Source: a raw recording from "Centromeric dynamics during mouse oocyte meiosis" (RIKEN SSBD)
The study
Confocal time-lapses of living mouse oocytes in meiosis, made to study SUMO, PIAS ligases, Sgo2 and PP2A at centromeres, and centromeric cohesion.

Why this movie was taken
It is one of several recordings of oocytes with dominant-negative PIAS tethered to kinetochores through a Rec8 fragment and CENP-C. By its name the fragment here is non-cleavable (nc); companion movies use a cleavable one. Rec8 is the meiotic cohesin subunit that separase cuts. Left panel: fluorescence, a maximum projection of 10 planes 2.6 µm apart; green is the mNeonGreen-tagged fusion, magenta is H2B-mCherry (chromosomes). Right panel: transmitted light, middle plane only. Field 30 µm, 0.119 µm per pixel. 145 frames, about 5.58 min apart, 0 to 803.2 min; the stage at time zero is not recorded. The projection loses depth, so separate objects may overlap. Contrast is fixed per channel for this movie alone, so weak green may be mostly background; images are smoothed (gamma 0.8) and bleaching is uncorrected. Four frames are missing and black. Jumps of the whole field are probably the microscope re-centring.

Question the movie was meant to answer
How do the chromosomes, and the tethered fusion where it can be seen, behave over time in an oocyte carrying the non-cleavable version?

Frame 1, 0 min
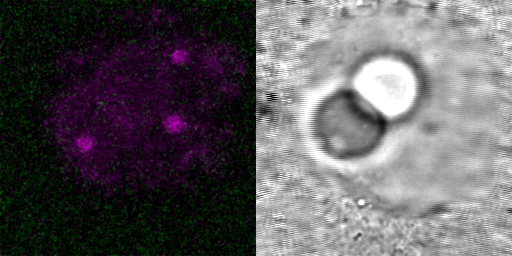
This is a mouse oocyte still in prophase I arrest, its large nucleus (the germinal vesicle) intact. Normally, a rise in CDK1 activity dissolves the nuclear envelope, homologous chromosomes condense as bivalents and a spindle aligns them. At anaphase I, separase cuts Rec8 cohesin along the arms. Sgo2 and PP2A protect centromeric Rec8, so sister chromatids stay together until meiosis II. PIAS ligases attach SUMO to target proteins. Here a dominant-negative PIAS is held at kinetochores through CENP-C and a Rec8 fragment separase should not be able to cut, so it should stay there through anaphase, testing whether local SUMOylation matters for chromosome behaviour or cohesion.

The nucleus shows as a smooth area, roughly 24 µm wide, against granular cytoplasm, and holds two touching nucleolus-like bodies, probably bright and dark because they lie at different depths. H2B-mCherry spreads faintly through it, with three compact foci about 2 µm wide, probably heterochromatin chromocentres. I see no bright chromatin ring around either body, which fits a less condensed, non-surrounded-nucleolus-like state, though signal this weak cannot settle it. No mNeonGreen foci rise above noise, so the fusion is not detectable yet; perhaps little has been made.

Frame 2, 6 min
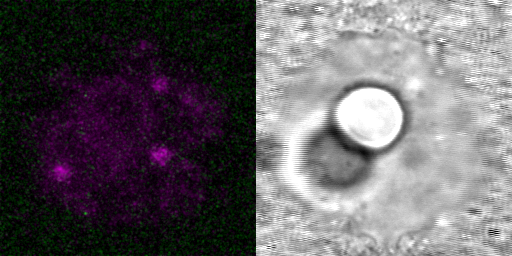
The oocyte remains arrested in prophase I. Its germinal vesicle still excludes the granular cytoplasm, and H2B-mCherry still fills it diffusely, so there is no sign yet of the envelope breakdown that CDK1 activation would bring.

The three chromatin foci and both nucleolus-like bodies shifted together by about 4 µm. This is probably the microscope re-centring, though drift of the whole nucleus is possible. Spacing between foci changed by only about 1 µm or less, within what slight rotation or the projection could produce, so they have neither gathered nor resolved into bivalents. The darker nucleolus-like body looks more blurred, more likely because the focal plane moved relative to it than because it is dissolving. Both bodies persist, which fits a nucleus that has not begun disassembling its nucleoli.

The mNeonGreen fusion still forms no foci above noise, so kinetochore tethering cannot be judged yet.

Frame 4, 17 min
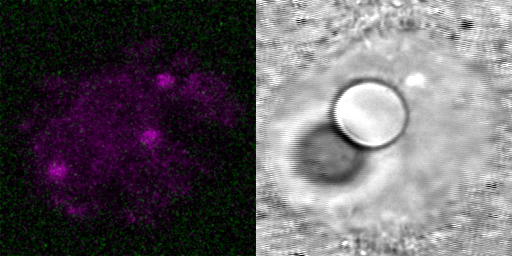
The oocyte is still in prophase I arrest. Its germinal vesicle still excludes the granular cytoplasm and both nucleolus-like bodies persist, so the movie gives no sign of envelope breakdown. The bodies' outlines sharpen as well as soften between frames, which supports a changing focal plane rather than dissolution.

The chromatin foci are not locked together. The upper and lower-left ones turn slightly, roughly in step with the nucleolus-like bodies, while the middle one comes about 1.5 µm closer to the upper one, mostly in the last 6 minutes. Tilting of the nucleus could cause this in projection, but so could real local movement. In other mouse oocytes, cytoskeletal forces from the cytoplasm agitate the nucleus and stir its contents, and that may be happening here. H2B-mCherry looks a little patchier, with a dim gap beside the middle focus, but I see no threads or bivalents that would show condensation.

The mNeonGreen fusion remains undetectable above noise.

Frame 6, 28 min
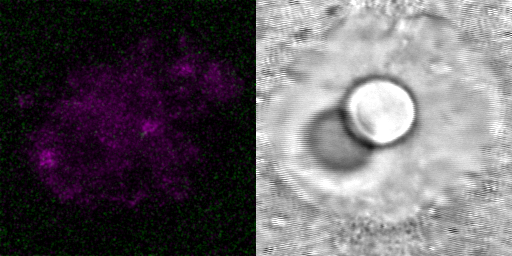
The oocyte remains in prophase I arrest. Its germinal vesicle still excludes the granular cytoplasm and both nucleolus-like bodies persist, so nothing shows that CDK1 has begun dismantling the nucleus. The bodies overlap slightly more, most simply because the pair turned.

The three main chromatin foci now spread apart. The upper and lower-left ones separate by nearly 3 µm, and the middle one moves about 1 µm away from both. This partly reverses the middle focus's earlier approach to the upper one, which argues against chromatin steadily gathering. Foci moving back and forth fits a nucleus being rocked or stirred by cytoplasmic forces, though tilting in the projection could contribute.

H2B-mCherry looks patchier and the foci dimmer and less compact, but no threads or bivalents emerge. Bleaching or a depth shift could account for the dimming, so I would not call it decondensation or early condensation. The mNeonGreen fusion still forms no foci above noise.

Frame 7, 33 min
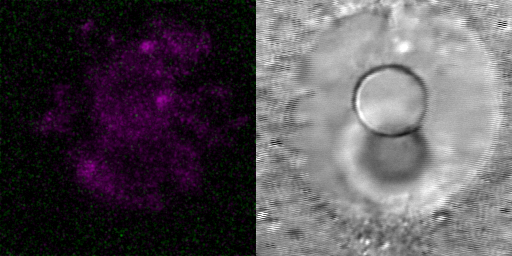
The germinal vesicle's contents have turned markedly while the oocyte stays in prophase I. The nucleolus-like pair swings by roughly 50–60° in under 6 minutes, and the three chromatin foci turn the same way by about 25–50°, if I have re-identified them correctly. The granular cytoplasm does not obviously follow, so the nucleus or its interior probably rotates within it. Motors or cytoplasmic stirring could drive this.

The turn is not rigid: the upper and lower-left foci come about 3.5 µm closer, undoing their earlier spread, though tilting may contribute. The middle focus stays near the rim of one nucleolus-like body as both turn, suggesting heterochromatin attached to its surface, though the projection cannot prove contact.

The foci look compact again, so their earlier dimming was not lasting decondensation. The smooth nuclear area persists and no bivalents emerge, giving no sign of envelope breakdown. The mNeonGreen fusion remains undetectable.

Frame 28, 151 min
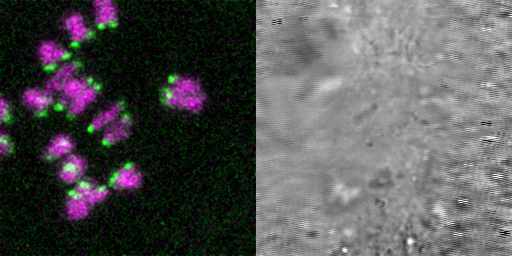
The oocyte has left prophase I arrest and is in prometaphase I. Envelope breakdown fell between 45 and 56 min, presumably as CDK1 became active: the germinal vesicle and its nucleolus-like bodies are still visible at 45 min, and by 56 min both bodies have gone, granular cytoplasm closes in on a smaller smooth zone, and diffuse H2B-mCherry has given way to condensing threads.

The mNeonGreen fusion first forms foci on the chromatin at 56 min and brightens through about 145 min. It comes to mark the bivalents' ends, as expected for mostly telocentric mouse chromosomes with kinetochores there. Its appearance so close to breakdown probably reflects access to, or loading at, kinetochores as well as accumulating protein.

The chromosomes first form a cluster about 17 µm wide at 67 min, resolve into separate bodies by about 85 min, then spread outward to more than 24 µm. Several outer ones, including one separated by a gap of nearly 5 µm at 151 min, point their foci inward and their arms outward. This fits the prometaphase belt known in mouse oocytes, where chromosomes congress along the surface of a still-rounded spindle (PMC12457643), but no spindle is labelled. Two parallel rods carry foci at both ends, perhaps stretched bivalents. Alignment is incomplete, and cohesin cleavage cannot yet be tested.

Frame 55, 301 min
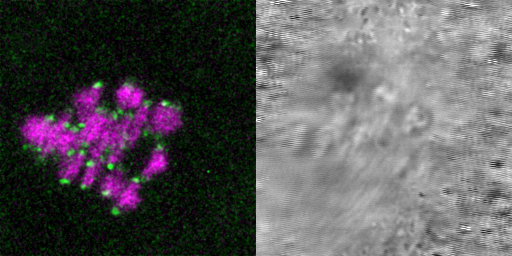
The oocyte is still in meiosis I, but its bivalents have gathered and now appear to be mostly bi-oriented. Chromosomes that were scattered across at least 26 µm now occupy about 19 by 15 µm, with no distant outlier. Many are drawn into parallel rods with mNeonGreen foci at opposite ends, as expected when homologous kinetochores are pulled toward opposite poles while arm cohesin resists. Parallel streaks in transmitted light follow the same oblique axis, probably the spindle axis. The two rods at 151 min were therefore likely early stretched bivalents.

The bivalents have not settled into a tight plate. They stay staggered along this axis and shift by micrometres within minutes, probably as kinetochore microtubules grow, shrink and correct attachments. Such movement is known in normal mouse oocytes a few hours after envelope breakdown, so it does not by itself indicate a PIAS defect.

The fusion remains at kinetochores, and no homologues have segregated, so its resistance to separase is still untested.

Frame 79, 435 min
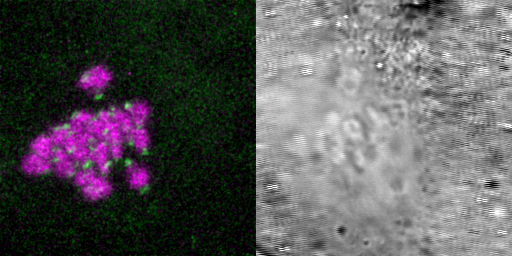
The oocyte is still in metaphase-like meiosis I, and one chromosome has left the group. Most bivalents remain side by side with mNeonGreen foci toward opposite edges, so homologous kinetochores are probably still pulled apart and held by arm cohesin. The rods have turned from their oblique axis, and by 435 min the cell edge has just entered the field beyond the group, so the spindle is probably turning and migrating toward the cortex, as it must before polar body extrusion.

The outlier was a body at the group's margin at 301 min. It stands clear by about 346 min and stays off through 435 min, with a gap of roughly 1.5–3 µm, while sliding sideways relative to the others. It lies off the group roughly along the axis of the rods, on the side away from the approaching cortex. A focus often faces the group, but its attachment, and whether it is a whole bivalent, are unclear. Lost bi-orientation could explain this; one chromosome cannot implicate PIAS.

The fusion's foci are about a third weaker in contrast than at 301 min, perhaps from bleaching. No homologues have segregated. With envelope breakdown a little over 6 hours ago, that is not clearly late, and separase resistance remains untested.

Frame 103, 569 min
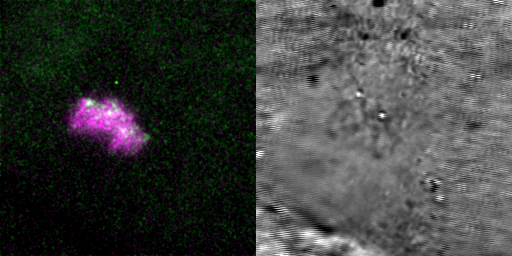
The oocyte completes anaphase I in this interval and extrudes a polar body. Through 513 min its bivalents stay in a metaphase-like group near the cortex, with the single outlier still a little more than 1 µm clear. At 519 min the chromosomes separate along the spindle axis as the cortex bulges. By 524 min two sets lie about 14 µm apart, the outer one in a granular polar body, with a faint chromatin strand between them, perhaps a lagging or trailing chromosome. Separase must therefore have cut arm cohesin, nearly 8 hours after envelope breakdown. The outlier is no longer distinct and presumably joined one set as they parted.

The set kept by the oocyte then compacts from about 11 by 9 µm at 541 min to a dense crescent of roughly 10 by 6 µm at 569 min, too tight to resolve individual chromosomes. Streaks running toward the polar body in transmitted light are probably the late-anaphase spindle. The mNeonGreen foci concentrate on the convex side facing away from the cell edge, as expected if kinetochores lead poleward and arms trail.

The fusion's foci show no drop across anaphase, consistent with non-cleavable Rec8, but retained fluorescence alone cannot prove that the linker is uncut. Sister centromeres are unresolved, so their cohesion cannot be judged.

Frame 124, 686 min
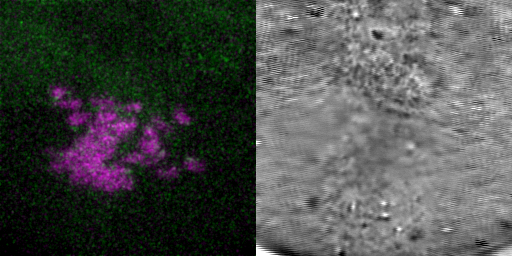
The oocyte has entered meiosis II without rebuilding a nucleus, but its chromosomes have not formed a plate. The dense crescent stays compact until about 586 min, then loosens and breaks into condensed bodies between 591 and 614 min, as expected when CDK1 activity rises again with no interphase. From about 597 to 630 min dense chromatin, most likely the polar body's, is visible at the edge of the field beside the cortex. The oocyte's own chromosomes lie in a smooth, granule-poor zone beneath the cortex, probably the spindle.

They spread across about 20 µm by 619 min, draw partly together by 641 min, and from 653 to 686 min neither align nor regroup further. Small bodies, roughly 1.5–2 µm wide, leave and rejoin the main mass within minutes, and by 686 min the set spans about 18 by 12 µm. Prometaphase II could explain such scatter, but so could sisters separating early, since single chromatids cannot bi-orient. Loss of centromeric cohesion through disturbed Sgo2–PP2A protection is one possible cause, but chromatids cannot be counted here.

The mNeonGreen foci fade almost to background between 591 and 614 min. That is too abrupt for bleaching alone. H2B-mCherry dims by about a third as the set spreads, so loss of overlap contributes, but dispersal or real loss of the fusion is also possible.

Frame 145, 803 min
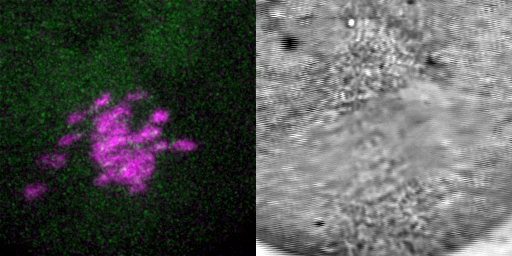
The oocyte has built a clearer spindle, probably that of meiosis II, but still cannot hold all its chromosomes on a plate. A streaked, granule-poor zone now runs obliquely through the cytoplasm, and many chromosomes have turned into rods, roughly 2–3 µm long, lying parallel to it, as expected when microtubules pull on them. Most had gathered into a loose band across the zone by 770 min, so part of the earlier scatter was probably prometaphase II.

Separate bodies nevertheless stay off both sides of the band through 803 min, shifting by micrometres between frames, with no sustained anaphase-like movement. Companion oocytes carrying the cleavable fragment keep a more compact group at this stage, two of them with individual chromosomes resolved, while another non-cleavable oocyte scatters much as this one does. Such persistent, two-sided scatter favours some sisters having separated early, leaving chromatids unable to bi-orient stably; mouse oocytes that lose centromeric Rec8 in meiosis I likewise enter meiosis II with single chromatids (PMC8629431). Mono-oriented sister pairs could look the same. With individual chromatids unresolved and so few oocytes, neither cohesion loss nor a PIAS effect is established.

The mNeonGreen fusion shows only weak, inconstant specks among the chromosomes, so its retention at kinetochores remains unproven.

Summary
This oocyte resumed meiosis, completed meiosis I with polar body extrusion, then failed to hold a full plate in meiosis II. Through 33 min it stayed in prophase I, its germinal vesicle rocking and turning. Envelope breakdown fell between 45 and 56 min, and the mNeonGreen fusion formed its first chromatin foci at 56 min. The chromosomes left a compact cluster, spread beyond 24 µm by 151 min with the fusion at bivalent ends, and regathered by about 229 min. Most then seemed stretched between opposite poles, arm cohesin resisting microtubule pull, while one stood off the group from about 346 to 513 min. Meanwhile the cortex drew near, so the spindle probably migrated.

Homologues separated at 519–524 min, nearly 8 hours after envelope breakdown, as expected once separase cuts arm cohesin. One set went into the polar body. The oocyte's set compacted into a crescent by 569 min, kinetochores apparently leading. Without reforming a nucleus, its chromosomes individualised between 591 and 614 min, scattered, and partly gathered by 770 min on what was probably a meiosis II spindle. At 803 min several still lay off both sides.

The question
The movie answers this partly. The fusion clearly sits at kinetochores throughout meiosis I, and its foci do not drop across anaphase I, consistent with a tether separase does not cut. Weak foci also remain in companion oocytes with the cleavable fragment, so fluorescence alone does not prove resistance. Between 591 and 614 min the foci fade almost to background, and later specks are inconstant, so lasting retention is not shown.

Most chromosomes appear bi-oriented, and homologues segregate in meiosis I, so this construct blocked neither. In meiosis II they stay scattered. One other non-cleavable oocyte scatters similarly, while three cleavable ones keep more compact groups. This fits early sister separation but also mono-oriented sister pairs. Chromatids are unresolved and the comparison is small, so the scatter cannot be firmly assigned to persistent PIAS inhibition.

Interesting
1. At 33 min the nucleolus-like bodies turned 50–60° in under 6 minutes, one chromatin focus staying near a body's rim. Cytoplasmic forces may turn the nucleus while heterochromatin stays attached. Turning is fairly sure, attachment is not. Faster three-dimensional imaging, with actin or microtubule inhibitors, would test both.

2. Kinetochore foci fade within about 25 minutes as the meiosis I crescent opens, too abruptly for bleaching alone, while diffuse mNeonGreen-channel signal near the chromosomes is stronger late in the movie. Fusion may leave kinetochores or accumulate elsewhere, but spreading of the chromosomes, depth or autofluorescence could contribute. Confidence is low. Uninjected controls, a second kinetochore marker and photobleaching recovery would help.

3. One chromosome stayed off the metaphase-like group for nearly three hours, yet anaphase I began with it still apart at 513 min, and a faint chromatin strand lay between the sets at 524 min. Anaphase may have started without full alignment. Whether that chromosome segregated correctly, or formed the strand, is unknown. Tracking it in the original z-stacks with labelled microtubules, alongside controls, would show.

